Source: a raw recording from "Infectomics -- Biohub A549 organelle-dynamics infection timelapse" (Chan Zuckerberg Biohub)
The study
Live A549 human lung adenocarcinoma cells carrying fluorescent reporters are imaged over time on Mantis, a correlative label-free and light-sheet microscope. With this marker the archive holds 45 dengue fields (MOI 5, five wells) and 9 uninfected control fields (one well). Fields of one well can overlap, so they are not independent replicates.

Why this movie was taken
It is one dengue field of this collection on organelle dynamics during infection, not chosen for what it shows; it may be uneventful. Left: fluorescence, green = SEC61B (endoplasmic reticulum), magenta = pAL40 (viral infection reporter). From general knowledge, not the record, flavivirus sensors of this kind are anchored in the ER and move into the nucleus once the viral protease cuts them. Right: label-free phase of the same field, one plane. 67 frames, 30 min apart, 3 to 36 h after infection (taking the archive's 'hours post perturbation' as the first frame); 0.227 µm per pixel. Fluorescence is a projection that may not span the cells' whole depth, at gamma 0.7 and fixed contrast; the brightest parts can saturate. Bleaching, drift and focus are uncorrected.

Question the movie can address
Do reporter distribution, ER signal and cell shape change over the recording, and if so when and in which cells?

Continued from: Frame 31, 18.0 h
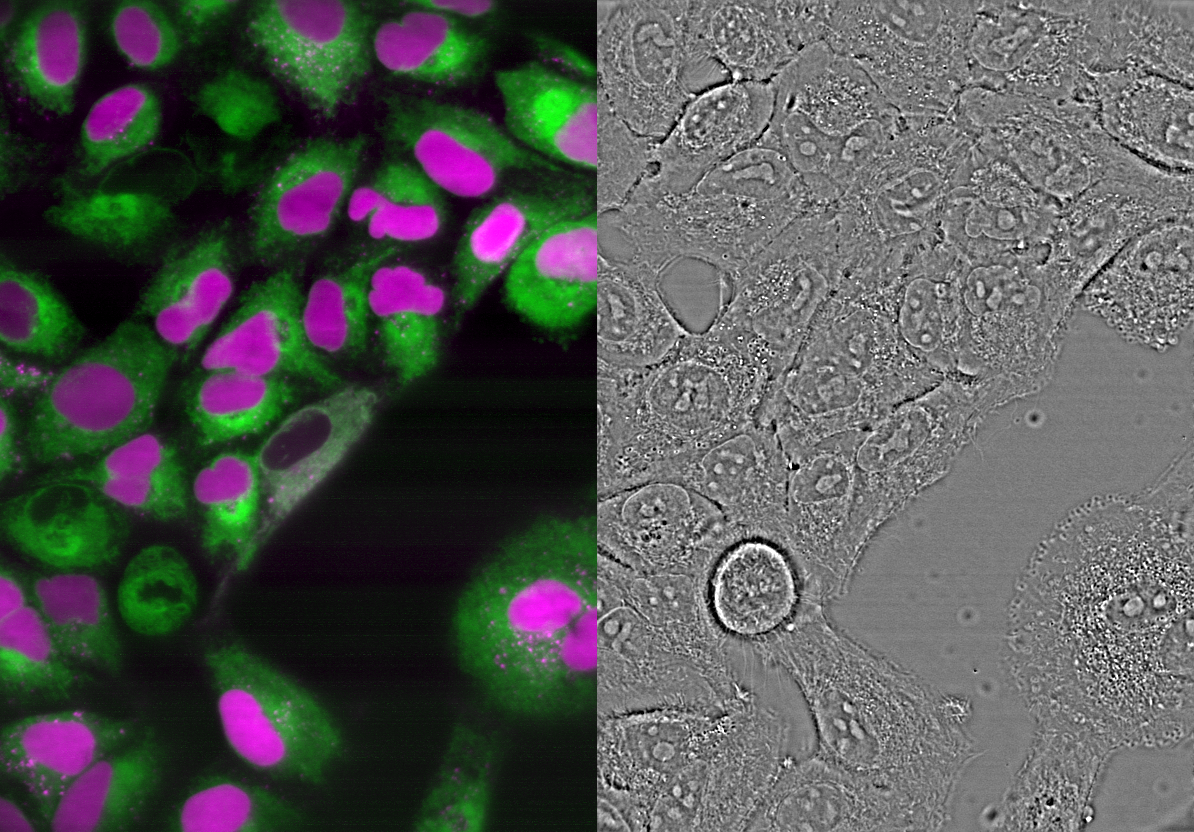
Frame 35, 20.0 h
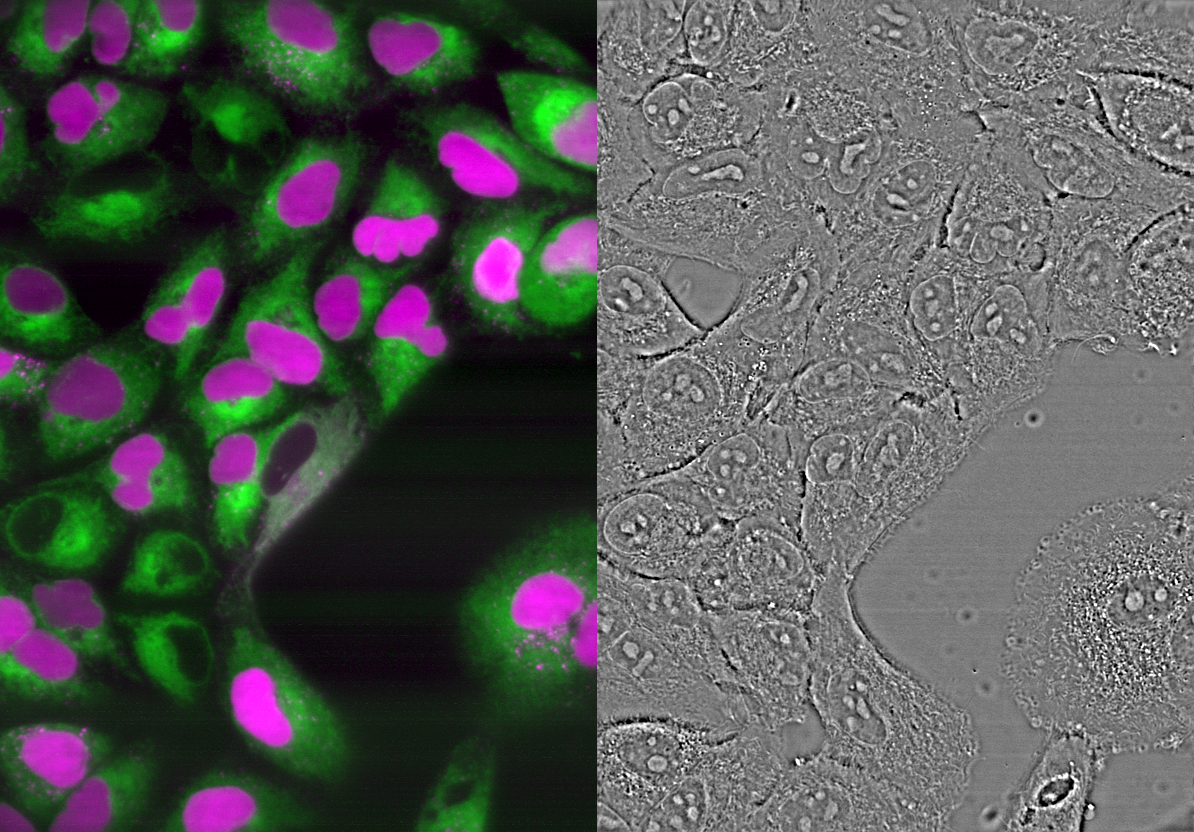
Mitosis finishes in the SEC61B-rich, reporter-poor lower-island cell. Two compact daughters are present at 18.5 h, SEC61B lines both re-formed nuclei by 19.0 h, and both have flattened by 20.0 h. Their nuclei stay dark, unlike those of protease-positive daughters, but with so little pAL40 this does not show they are uninfected.

Nuclear shape keeps changing while envelopes still hold reporter. In the upper-right daughters, one side lobe is drawn back against the main body, leaving a comb-like nucleus, while the sister's scallops coarsen into one large side lobe. A still-compact upper-left cell, probably newly divided, spreads and its smooth nucleus becomes lobed by 19.0 h. A central daughter's angular nucleus instead becomes rounder. Post-mitotic reassembly and cytoskeletal pulling remain plausible; infection is not excluded.

The slender cell near the lower right edge develops a refractile body from about 19.0 h that enlarges as a SEC61B-poor gap opens, probably a vacuole. The right-edge cell still excludes pAL40 from its nucleus.

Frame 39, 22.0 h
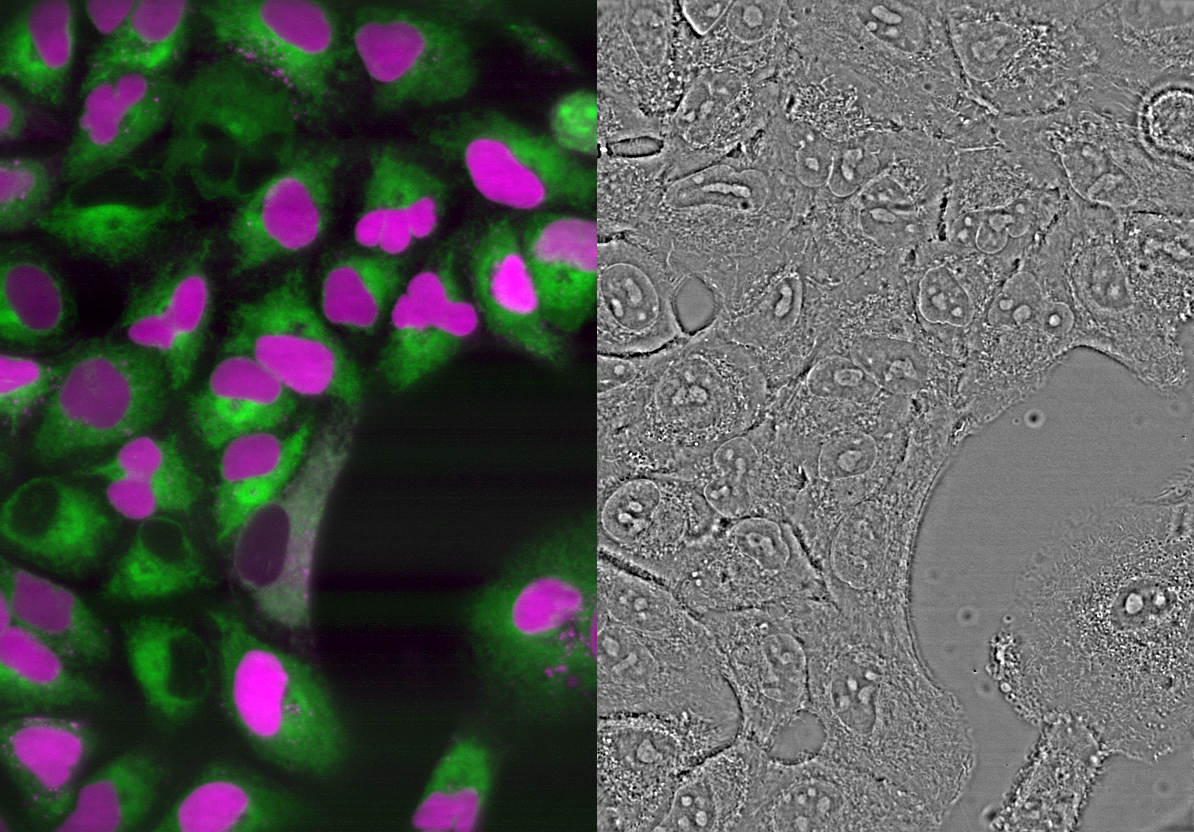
The slender lower-right cell survives its vacuole. The vacuole has shrunk to a small remnant at 20.5 h; the cell is a smooth oval with dispersed pAL40 at 21.0 h, then flat with nuclear reporter by 21.5 h. That sequence fits mitosis with a sister outside the field, though only one cell is visible. The large spread cell beside it forms one or two round, clear vacuoles between 20.5 and 21.5 h without other change. A left-edge cell rounds at 21.5 h and probably divides by 22.0 h. The SEC61B-rich cell at the upper right edge rounds by 21.5 h with pAL40 spread through it, probably entering mitosis; its outcome is open.

The upper-right daughters keep comb-like and now three-lobed nuclei filled with reporter, so their deformation persists without gross leakage. In a reporter-poor upper-left cell with a lobed nucleus, the compact juxtanuclear SEC61B patch disperses by 21.0 h, perhaps as the cell flattens; its neighbours do not follow.

The right-edge cell slides along the island margin, its nucleus still darker than its cytoplasm, while the margin smooths into an arc, probably through spreading and edge tension.

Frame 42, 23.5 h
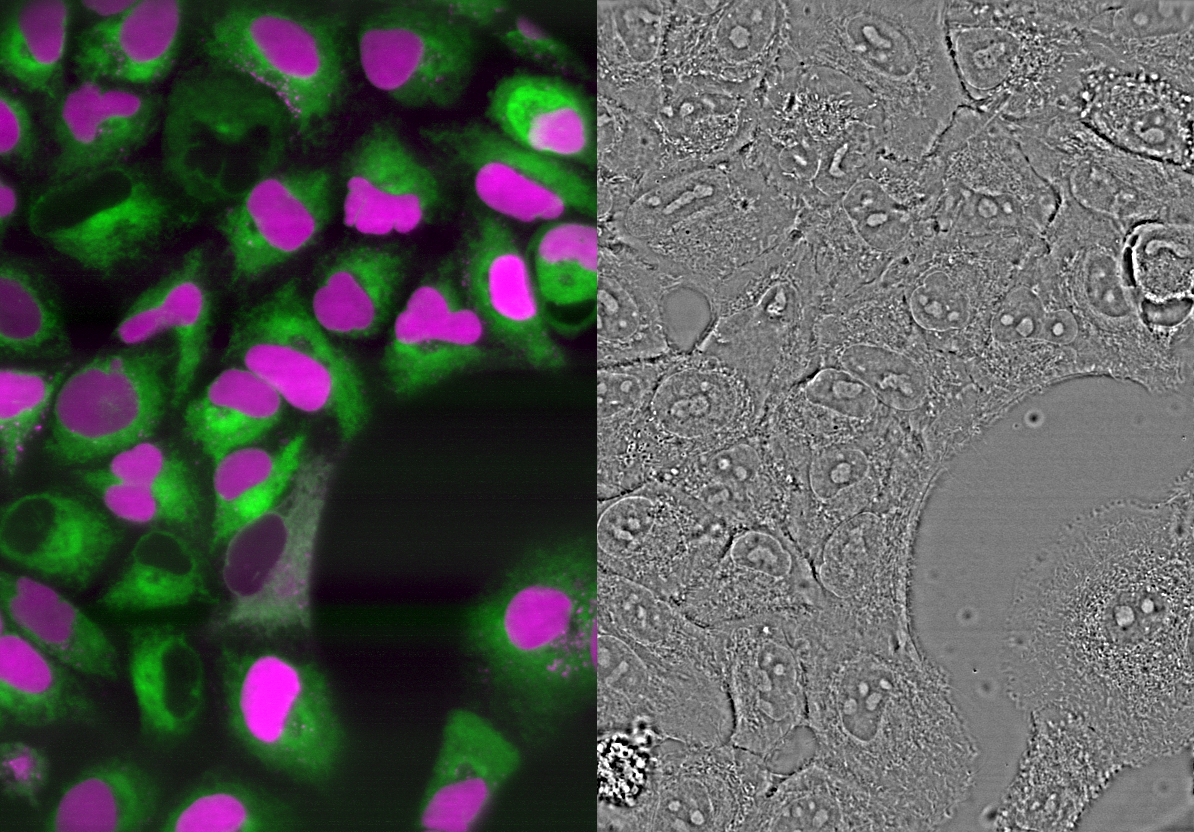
The first probable death in this field appears, in the protease-positive cell at the lower left corner. It is still flat with bright nuclear pAL40 at 22.5 h, but by 23.0 h it has shrunk to a densely blebbed body with little SEC61B signal, and its reporter is confined to a small, irregular remnant that persists at 23.5 h. Mitotic neighbours instead spread pAL40 through the cell, so apoptosis is the likelier reading. Its timing fits infection as a cause, but one cell cannot establish that.

The SEC61B-rich upper-right cell was probably dividing: pAL40 reappears in a re-forming nucleus at 22.5 h and fills it by 23.5 h as the cell lengthens, with any sister out of view. Below it, another edge cell rounds up by 23.0 h beside a SEC61B-poor crescent yet keeps pAL40 in its nucleus. That argues against open mitosis and suggests partial detachment or a vacuole.

The comb-like nucleus becomes blockier without leaking reporter, and most cells keep a reticular ER.

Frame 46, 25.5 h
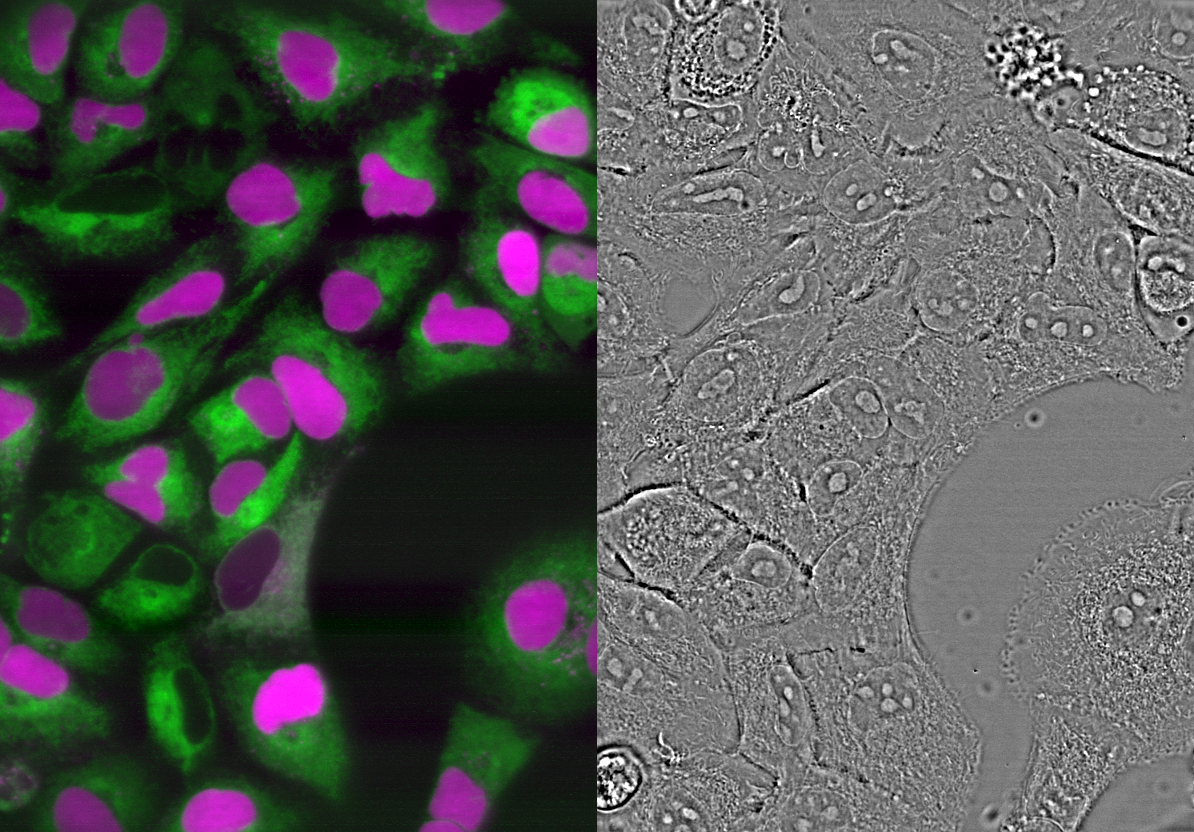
A second protease-positive cell probably dies abruptly, while another begins a different change, filling with vacuoles. The cell at the top of the field still has a filled nucleus at 24.5 h, though its outline has become irregular. By 25.0 h it is a densely blebbed body with only scattered SEC61B fragments around it and no clear nuclear pAL40. That fits apoptosis, although part of a rounded body could lie outside the fluorescence projection. The first dead cell has meanwhile lost its blebs and become a smooth body with fading reporter, perhaps through secondary loss of membrane integrity.

In the upper-left corner, a protease-positive cell turns coarsely granular at 25.0 h and by 25.5 h is packed with small clear vacuoles. Its smooth nucleus keeps its pAL40, so the envelope is not grossly leaky. Swollen ER or dilated endosomes could produce this.

A reporter-poor cell on the left probably enters mitosis: by 25.5 h its dark nuclear space has vanished, SEC61B is spread through it, and its margins have drawn in. The detached-looking right-edge cell loses its SEC61B-poor crescent but keeps its nuclear reporter, again arguing against open mitosis.

Lobed nuclei keep reshaping without leaking. The island-margin cell's nucleus remains dim, yet its pAL40 is about a quarter stronger than at 22 h with SEC61B over it unchanged, so late, slow cleavage is possible.

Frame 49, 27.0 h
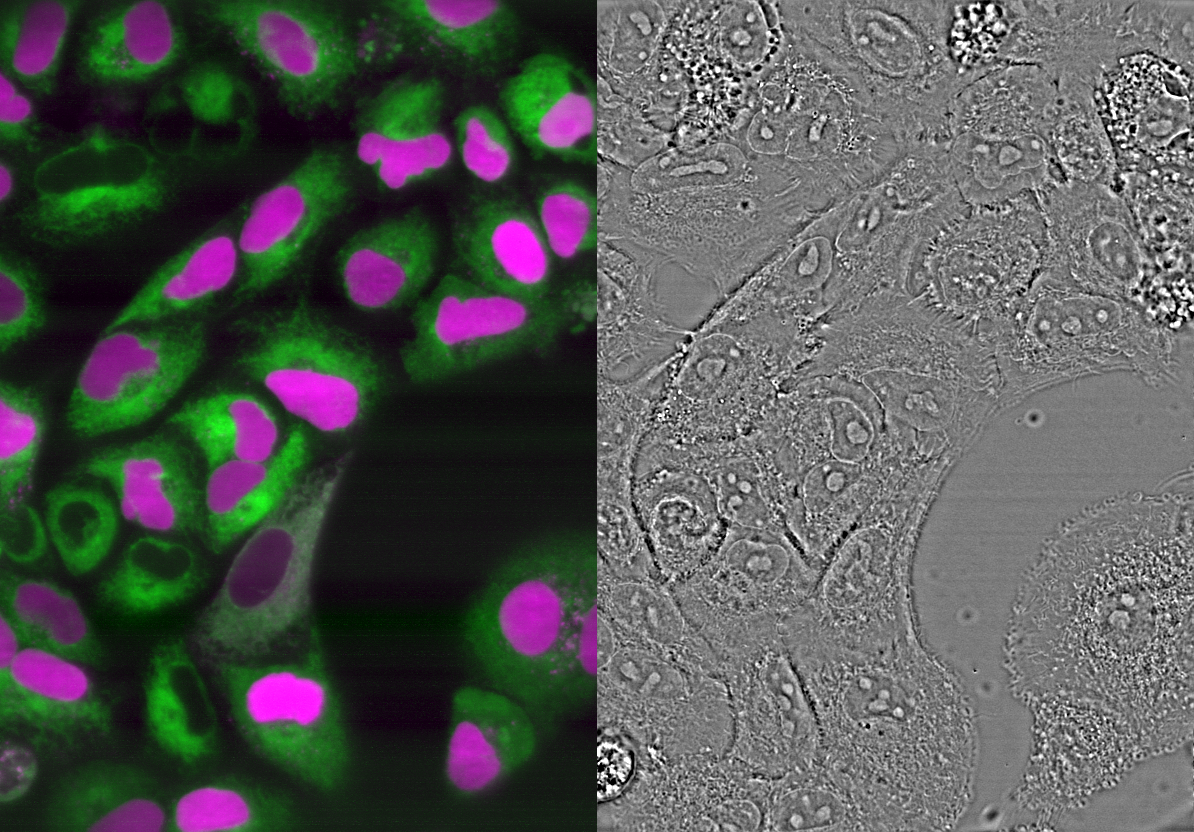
Division and death now run side by side among protease-positive cells. Near the right edge, one cell releases its nuclear pAL40 throughout a tapering body at 26.0 h, is two rounded cells at 26.5 h, and has two reporter-filled daughter nuclei by 27.0 h. So even a day after infection, cells with cleaved reporter can still divide and resume nuclear import. The reporter-poor left cell was indeed in mitosis: it divides by 26.5 h, and SEC61B surrounds both dark nuclei.

The neighbouring detached-looking cell breaks into blebs by 26.5 h, with only a small pAL40 remnant. Its earlier rounding with nuclear reporter retained was therefore probably a prelude to death. An upper-left cell with a lobed nucleus probably dies too: its reporter shrinks to a patch at 26.5 h and is gone by 27.0 h, leaving debris. That makes four probable deaths since 23 h; such bodies are rarer in uninfected fields at this stage, which favours dengue damage without proving it.

The vacuolated cell above that debris is densest with vacuoles at 26.0 to 26.5 h, and they thin out by 27.0 h around an intact nucleus, so vacuolation did not lead straight to death. The SEC61B-rich upper-right cell looks increasingly granular but keeps its nuclear reporter. In the island-margin cell nuclear pAL40 has risen to about its cytoplasmic level, still far below its neighbours.

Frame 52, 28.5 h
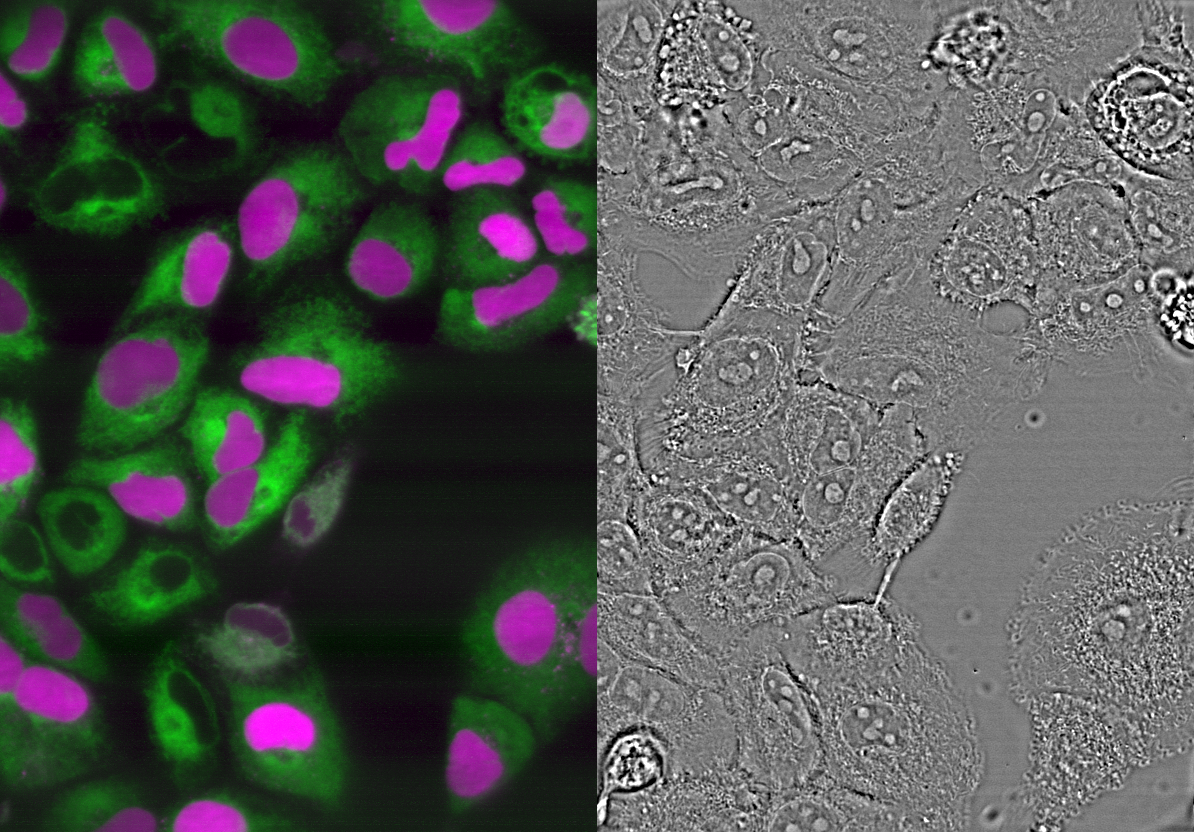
The island-margin cell, the last reporter-rich cell to gain nuclear pAL40, now divides. Still spread at 27.5 h, it contracts to a teardrop at 28.0 h, with both reporters reduced in a central zone that is probably chromosomes and spindle. By 28.5 h it is two cells, apparently joined by a thin strand that may be the intercellular bridge or a retraction fibre. Their re-forming nuclei return at about the mother's modest level, roughly equal to the cytoplasm, unlike the bright nuclei of protease-positive daughters. Mitosis alone therefore does not load pAL40 into nuclei here, as expected if most reporter is still intact on ER membrane. Uninfected fields hold nuclei at about half the cytoplasmic level, so this cell probably carries late or weak cleavage; slight leakage of free reporter is not excluded.

The SEC61B-rich upper-right cell rounds into a thick-rimmed, granular body, and gaps open in its ER by 28.5 h. It keeps nuclear pAL40, so vacuolation or early degeneration is likelier than mitosis. The upper-left cell that was packed with clear vacuoles instead becomes edged with dense beads by 27.5 h, its nucleus still filled.

The upper-right daughters' nuclei lengthen and bend without obvious leakage, and most other cells keep a reticular ER.

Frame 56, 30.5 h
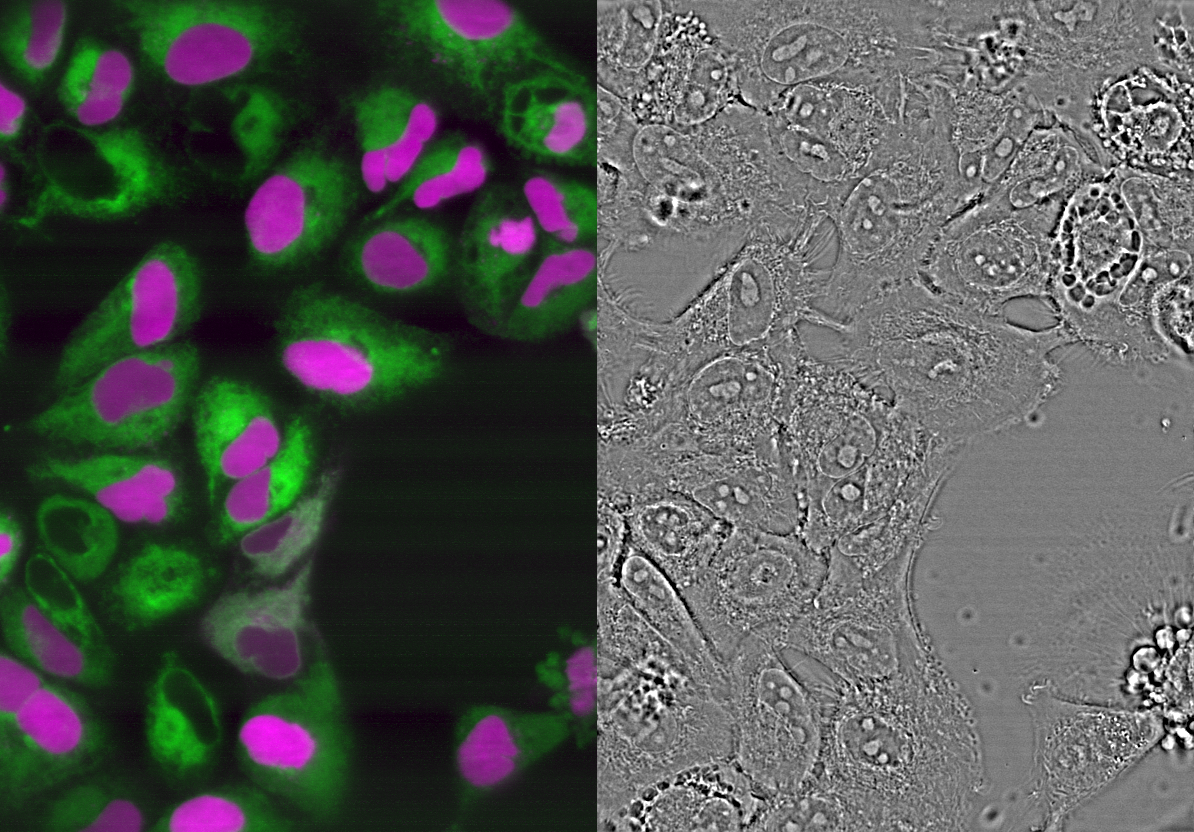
Vacuolation now spreads to further protease-positive cells, which keep reporter in their nuclei as they fill. A right-edge cell shows a ring of small clear vacuoles around its nucleus at 29.0 h. These swell by 29.5 to 30 h as the nucleus crumples, shrinking from about 80 to 52 µm² between 29 and 30.5 h. The SEC61B-rich upper-right cell is further along, its ER reduced to a honeycomb between large gaps, and a bottom-edge cell gains its own ring of vacuoles by 30.0 h. Swollen ER or dilated endosomes could both do this; SEC61B around the gaps does not settle which.

Death can also be abrupt. The large protease-positive cell at the lower right is flat at 30.0 h, but by 30.5 h its territory is empty and a cluster of blebs with nuclear reporter, probably that cell, lies at the field edge.

The island-margin daughters instead respread and rejoin the margin, which smooths into an arc. At 29.0 h the lower one has a small second nuclear compartment beside a notched main nucleus, and only the main one is evident by 30.0 h; mis-segregation or a lobe passing out of view could explain this. Their nuclear pAL40 rises a little further, still short of protease-positive neighbours, consistent with slow cleavage.

